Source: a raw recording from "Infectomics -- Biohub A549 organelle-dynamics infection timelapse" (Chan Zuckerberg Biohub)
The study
The archive films live A549 human lung adenocarcinoma cells carrying fluorescent reporters, with paired light-sheet fluorescence and label-free imaging, to follow cells with and without flavivirus. This experiment has uninfected wells and wells given dengue virus at MOI 5.

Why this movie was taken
It is one of 9 uninfected control fields (no virus or vehicle added), for comparison with 45 dengue fields. Fields of one well may overlap. Left panel: green = G3BP1, a cytosolic protein that gathers in stress granules; magenta = pAL40, a viral infection reporter. From general knowledge, not the record, such sensors are anchored in the endoplasmic reticulum and move into the nucleus when cut by the viral protease. Right panel: label-free phase of the same field, one plane. 67 frames, 30 min apart, from 5 h to 38 h after the other wells were infected; 0.227 µm per pixel. Fluorescence is a projection that may not span the full cell depth, shown at gamma 0.7 with fixed contrast; the brightest parts can saturate. Bleaching, drift and focus are uncorrected. The recording was not chosen for any event.

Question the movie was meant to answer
Without virus, how are G3BP1 and the infection reporter distributed in the cells, and do these distributions, or the cells' shape, position and number, change over the recording?

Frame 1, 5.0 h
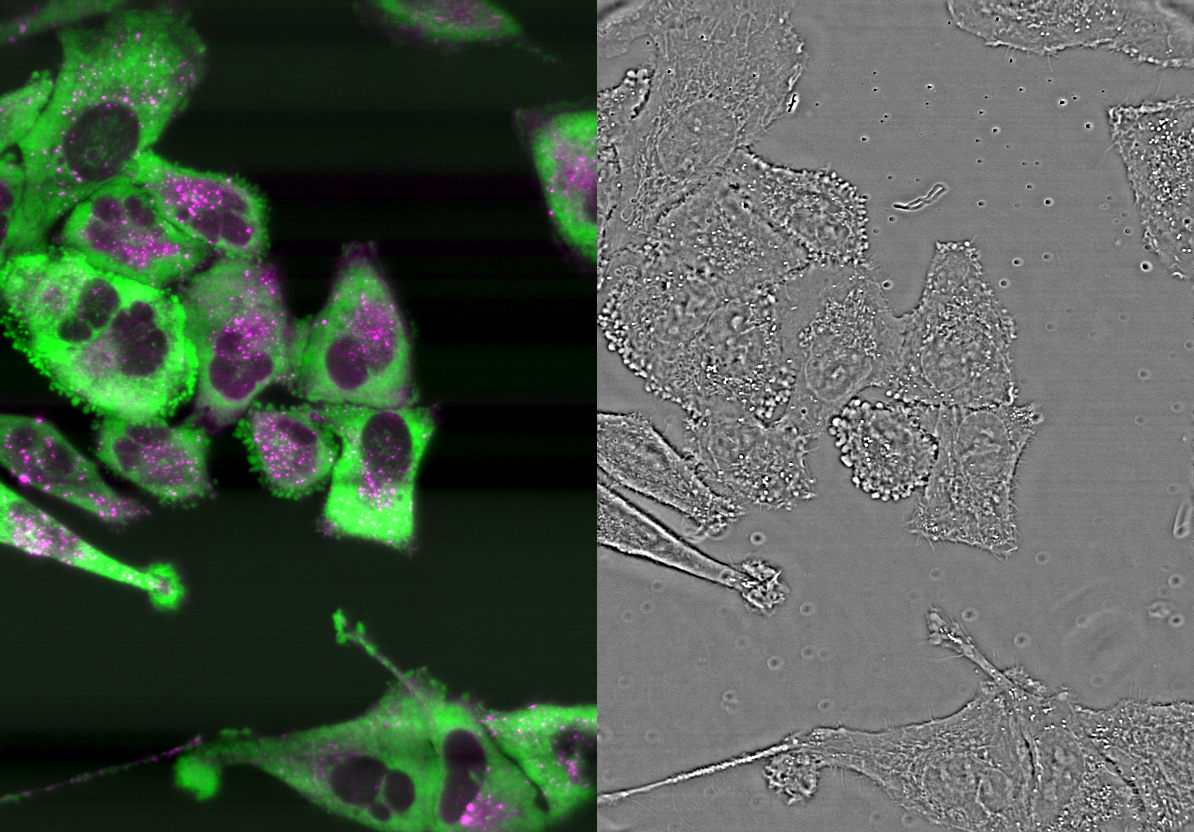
These are A549 cells, a lung adenocarcinoma line that spreads, crawls and divides in small epithelial islands, here without virus. G3BP1 is an RNA-binding protein: in unstressed cells it is dispersed in the cytosol, and when translation initiation stalls it condenses with untranslated mRNA into stress granules. pAL40 is the infection reporter. If it works like a published sensor that a transmembrane segment anchors in the ER until dengue protease frees its nuclear-targeted part [PMC12336820], this control asks how both proteins behave with no protease present, and how much cells change on their own.

At 5 h the cells look mostly unstressed by the G3BP1 measure: it fills the cytoplasm smoothly, is excluded from nuclei and forms no clear granules, although its level differs greatly between cells. pAL40 shows an intact, membrane-bound pattern. It outlines many nuclei as a thin rim, as expected of the nuclear envelope, which is continuous with the ER, and fills a perinuclear haze. Bright puncta lie over this, probably aggregates or lysosomes; nuclear interiors carry only a haze, which the projection could contribute.

Several cells have lobed or multiple nuclei, suggesting earlier faulty divisions. Rounded, G3BP1-filled blebs stud some cell margins, suggesting active cortical contraction or incomplete spreading, while elongated cells extend thin processes, some ending in ruffled, blebby tips.

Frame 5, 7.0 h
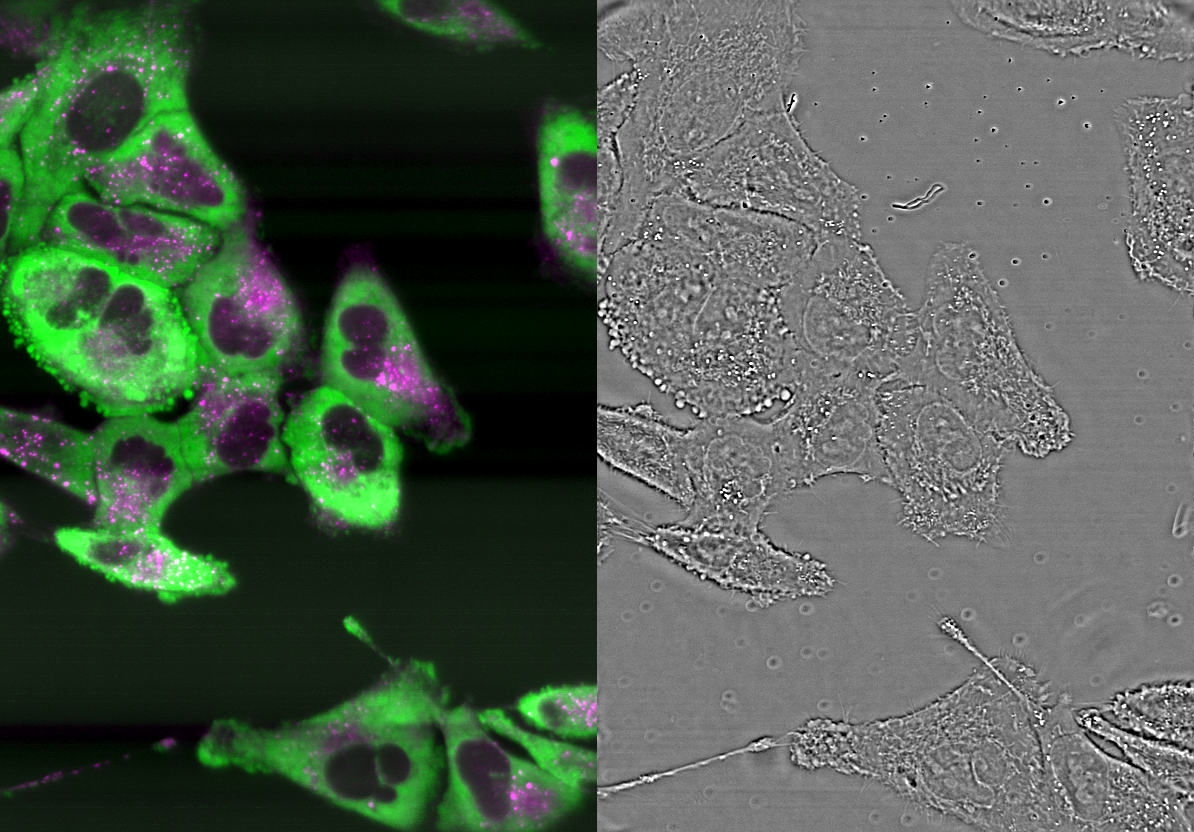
A cell at the edge of the lower group divides: it rounds up by 5.5 h, separates into blebbing bodies by 6.0 h, and by 6.5 h two elongated daughters are flattening. Mitotic cells round by loosening adhesions and stiffening the actomyosin cortex, and daughters often bleb until they re-adhere. The round, blebbed cell in the island spreads between its neighbours by 5.5 h and loses its blebs, which supports incomplete spreading there; it may have been a recent daughter. The large, apparently multinucleate cell stays blebbed, so it either spreads more slowly or blebs for another reason.

The triangular cell, whose nucleus is lobed, probably repolarizes: it builds a new ruffled protrusion as its pAL40 cluster shifts to that side of the nucleus, as organelles gathered around a reorienting centrosome would. A bright spindle-shaped cell crawls in, drawing up its rear.

G3BP1 remains largely diffuse, without convincing granules, and pAL40 remains punctate without clear nuclear gain, so movement and division alone produce neither stress nor infection readouts here.

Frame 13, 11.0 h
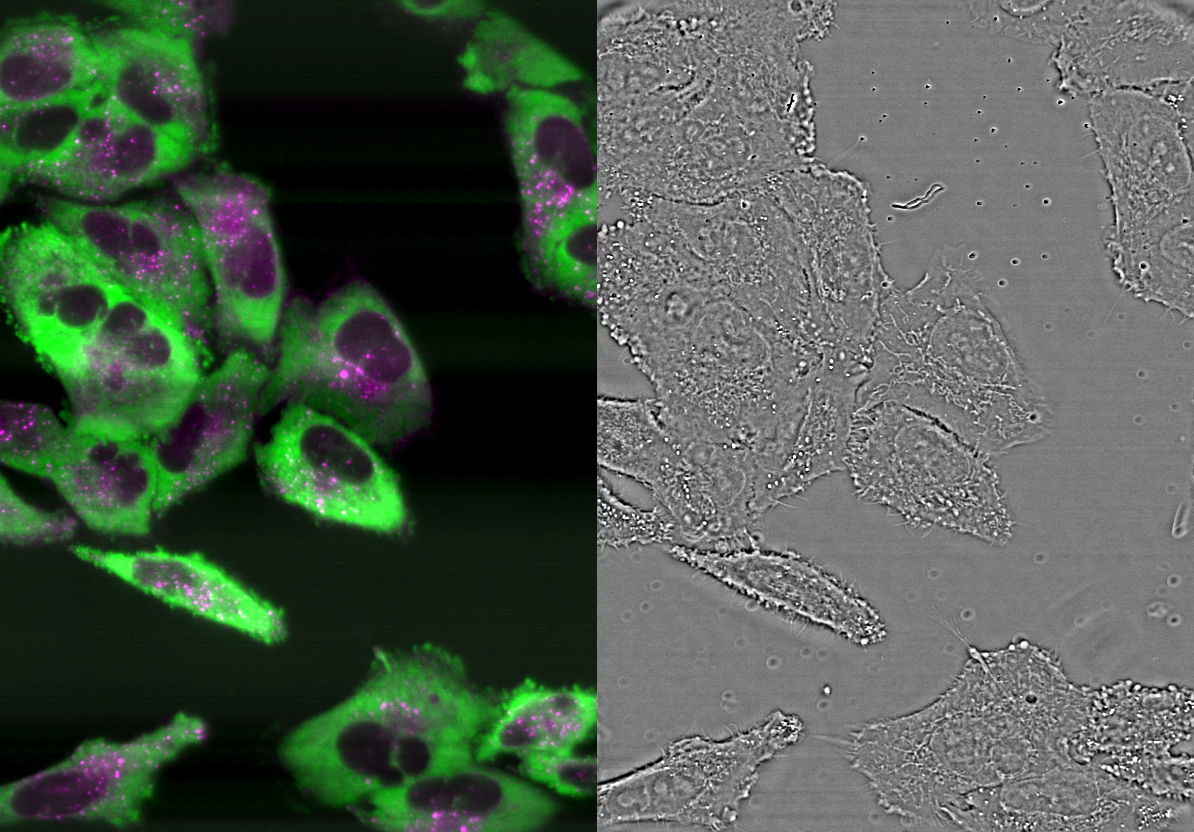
An upper-island cell divides. Its large nucleus is distinct at 8.5 h; by 9.0 h G3BP1 fills that region except for an irregular dark patch, probably condensed chromosomes, consistent with nuclear envelope breakdown. The cell draws in its margins and leaves short retraction fibres, yet stays fairly flat. By 9.5 h it has split into two bodies, each with a small G3BP1-poor nucleus, and by 10.0 h the daughters spread with larger nuclei. G3BP1 stays diffuse, so this redistribution reflects loss of the nuclear barrier rather than stress.

The apparently multinucleate cell flattens between its neighbours from 8.5 h and loses most of the large blebs on its island side, as expected if it had been incompletely spread. A thin boundary now runs between its nuclei, so it is probably two abutting cells.

The triangular cell abandons its ruffled tip by 8.5 h and spreads broadly toward the island, while the cell beside it elongates with pAL40 ahead of its nucleus. The spindle-shaped cell separates from the island, and another crawls in near the lower group. pAL40 shows no clear nuclear gain, and its punctate pattern moves with each cell's reorganizing cytoplasm.

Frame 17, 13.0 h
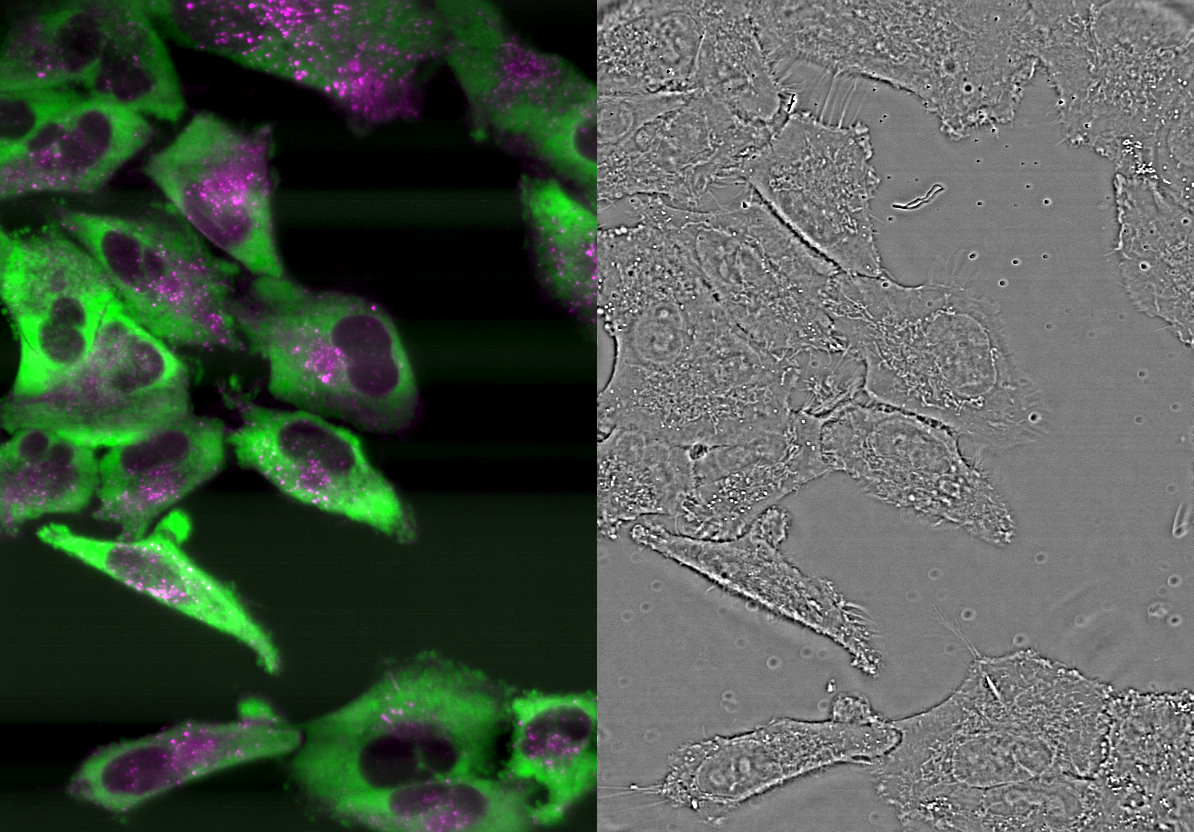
The cells are remodelling the island by protruding, making contact and withdrawing. A pAL40-rich, low-G3BP1 cell at the top edge extends a ruffled lobe along the island at 12.0 h, withdraws it, and by 13.0 h spreads as a broad sheet into the gap toward the opposite cells. Thin parallel strands still join its margin to the cell below, probably retraction fibres held by residual adhesions.

The lower crawling cell reaches out by 11.5 h, contacts the lower group by about 12.5 h, then draws in its rear. The spindle-shaped cell loses its ruffled lower tip after 12.0 h and forms a lobe toward the island by 13.0 h, so its front is unstable.

One island cell abruptly withdraws its arm after 12.5 h, opening a gap as its pAL40 puncta gather on the other side of the nucleus. The boundary between the nuclei of the bright pair stays visible, again fitting two abutting cells.

Through all this, G3BP1 forms no convincing granules and pAL40 shows no clear nuclear gain.

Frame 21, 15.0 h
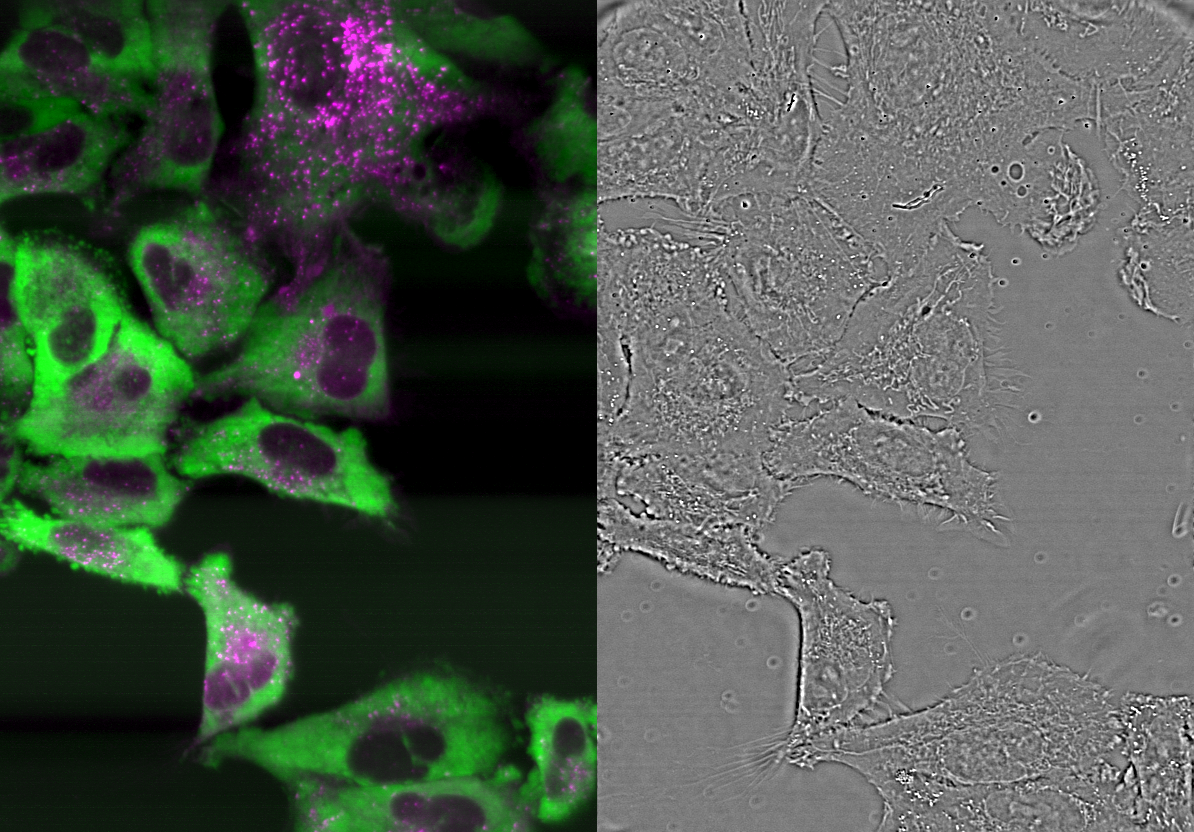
The migrating cells change partners on contact. The lower crawling cell turns from the lower group and, by 13.5 h, meets the lower tip of the spindle-shaped cell. That cell then reverses toward the island, while the crawler follows and thins to a narrow bridge, its rear still held by retraction fibres. This resembles contact inhibition of locomotion, though slow detachment suggests transient adhesion.

The pAL40-rich top cell keeps advancing and by 15.0 h reaches the triangular cell with the lobed nucleus, whose own ruffled lobe had appeared at 14.0 h and then retracted. Round, fluorescence-poor vesicles beside a ruffled lobe at the top cell's edge are probably macropinosomes. Its nucleus, now in view, stays darker than the surrounding puncta, giving no sign of reporter release.

The elongated island cell next to the triangular one withdraws toward the upper island after 13.5 h, and its pAL40 cluster fades without clear nuclear gain, perhaps through dispersal or focus. The island cell below it, also with a lobed nucleus, shortens and rounds by 15.0 h. G3BP1 still forms no convincing granules.

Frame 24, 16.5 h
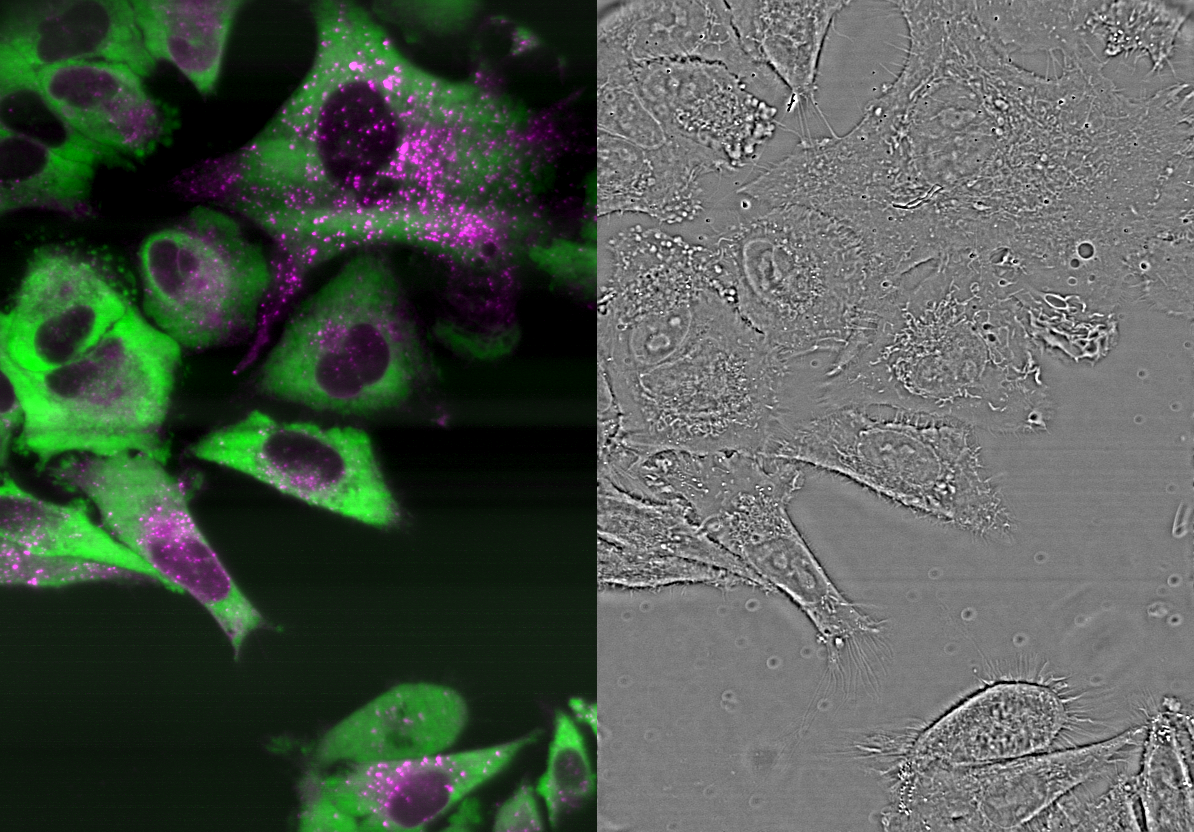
The lower crawling cell now commits to the island. It frees most of its rear by 15.5 h, elongates by 16.0 h, and by 16.5 h spreads a broad front against or beneath the island's lower edge. Its pAL40 cluster lies ahead of the nucleus while retraction fibres trail behind, fitting sustained front-rear polarity.

In the lower group, the cell with a lobed or double nucleus probably enters mitosis. Between 16.0 and 16.5 h it contracts to a thick oval, leaves retraction fibres around its margin, and G3BP1 covers the former nuclear region. Nuclear envelope breakdown would explain this, but cell thickening under projection could mimic it until division is seen.

The top cell's lobe between its two neighbours narrows to a pAL40-lined tail, probably under tension as it withdraws. Its nucleus is now sharply dark, strengthening the case against reporter release. A clear seam in the bright island "multinucleate" cell confirms at least two cells. G3BP1 still forms no convincing granules.

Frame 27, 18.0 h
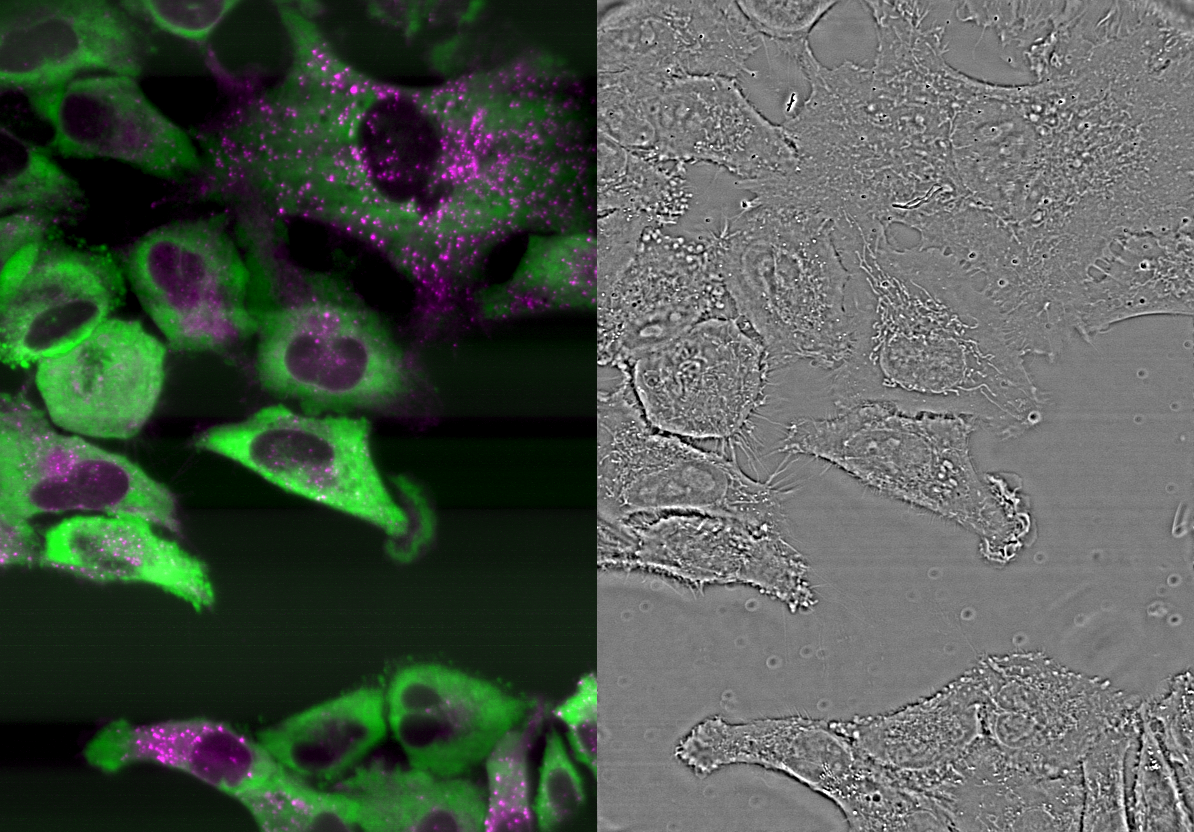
The lower-group cell divides, confirming that its earlier G3BP1 redistribution marked mitosis. Its cortex furrows into two lobes by 17.0 h, and by 17.5 h the flattening daughters again exclude G3BP1 from re-formed nuclei. In the island, the lower cell of the bright pair probably follows: between 17.5 and 18.0 h it rounds, and G3BP1 fills its nuclear region except for a dark central patch, possibly condensed chromosomes.

The lower crawling cell pulls in its rear by 17.0 h and settles along the island edge. Its pAL40-lined protrusion meets the bright cell at the island's lower margin, below the triangular cell, which by 17.5 h builds a ruffled lamellipodium at its opposite end, consistent with contact inhibition of locomotion. In the lower group, a pAL40-rich cell polarizes outward from 17.0 h, its puncta gathering between nucleus and ruffled tip. The top cell withdraws its tail by 17.5 h.

G3BP1 forms no convincing granules even during division. pAL40 puncta overlie some nuclei without sustained nuclear filling, giving no sign of reporter release.

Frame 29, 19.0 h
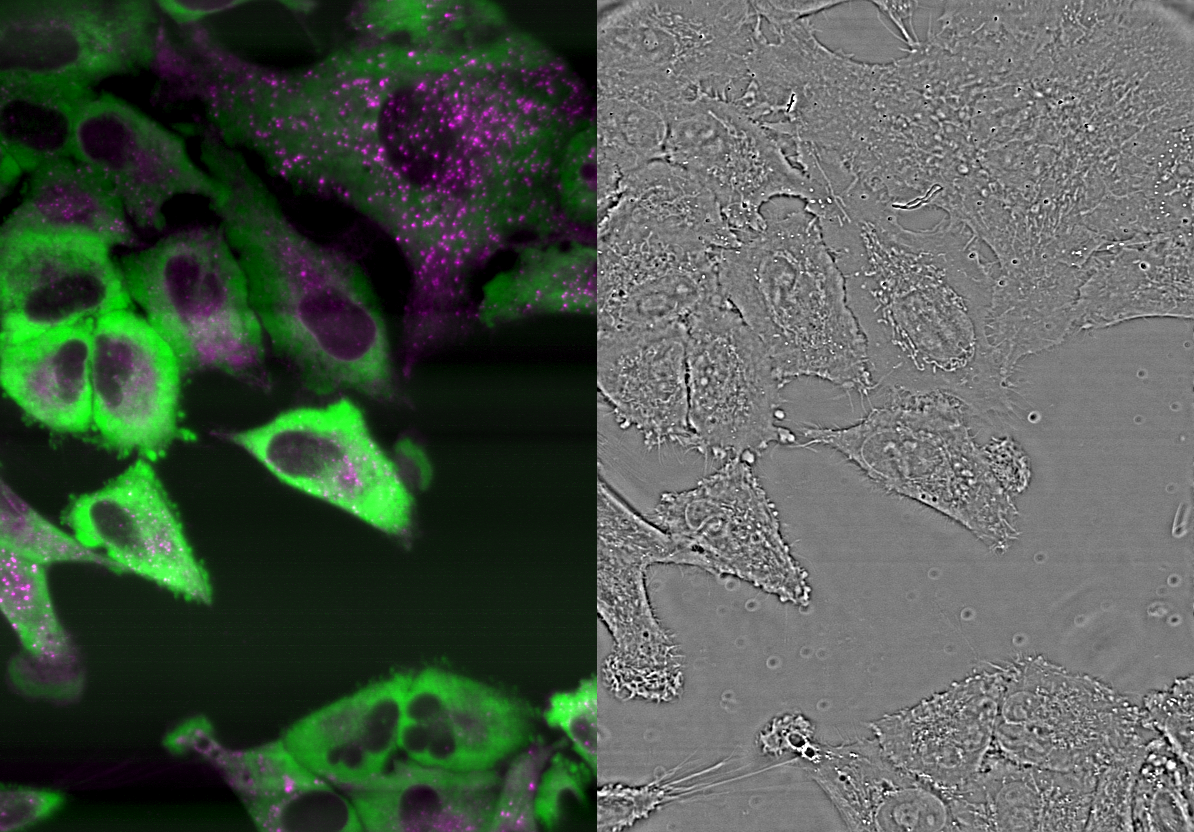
The island cell completes mitosis, confirming the earlier reading of its dark centre as condensed chromosomes. By 18.5 h G3BP1 is excluded from two parallel bands and fills the gap between them, as expected of chromatids separating in anaphase. By 19.0 h two daughters share a straight boundary, exclude G3BP1 from re-formed nuclei and bleb at their free edge.

The lower-group daughters now both have multilobed nuclei. Their mother's nucleus was lobed or double, so chromosomes probably segregated or re-enclosed unevenly.

The polarized pAL40-rich cell breaks free of the lower group by 18.5 h and has almost left the field by 19.0 h, trailing long retraction fibres; a neighbour extends a ruffled tip into its place. Below the dividing cell, the crawler withdraws and the bright cell beside it, probably the earlier spindle-shaped cell grown triangular, reaches into the space toward the daughters.

G3BP1 stays free of convincing granules. pAL40 puncta overlie the large top cell's less distinct nucleus without filling it, probably reflecting projection or focus rather than release.

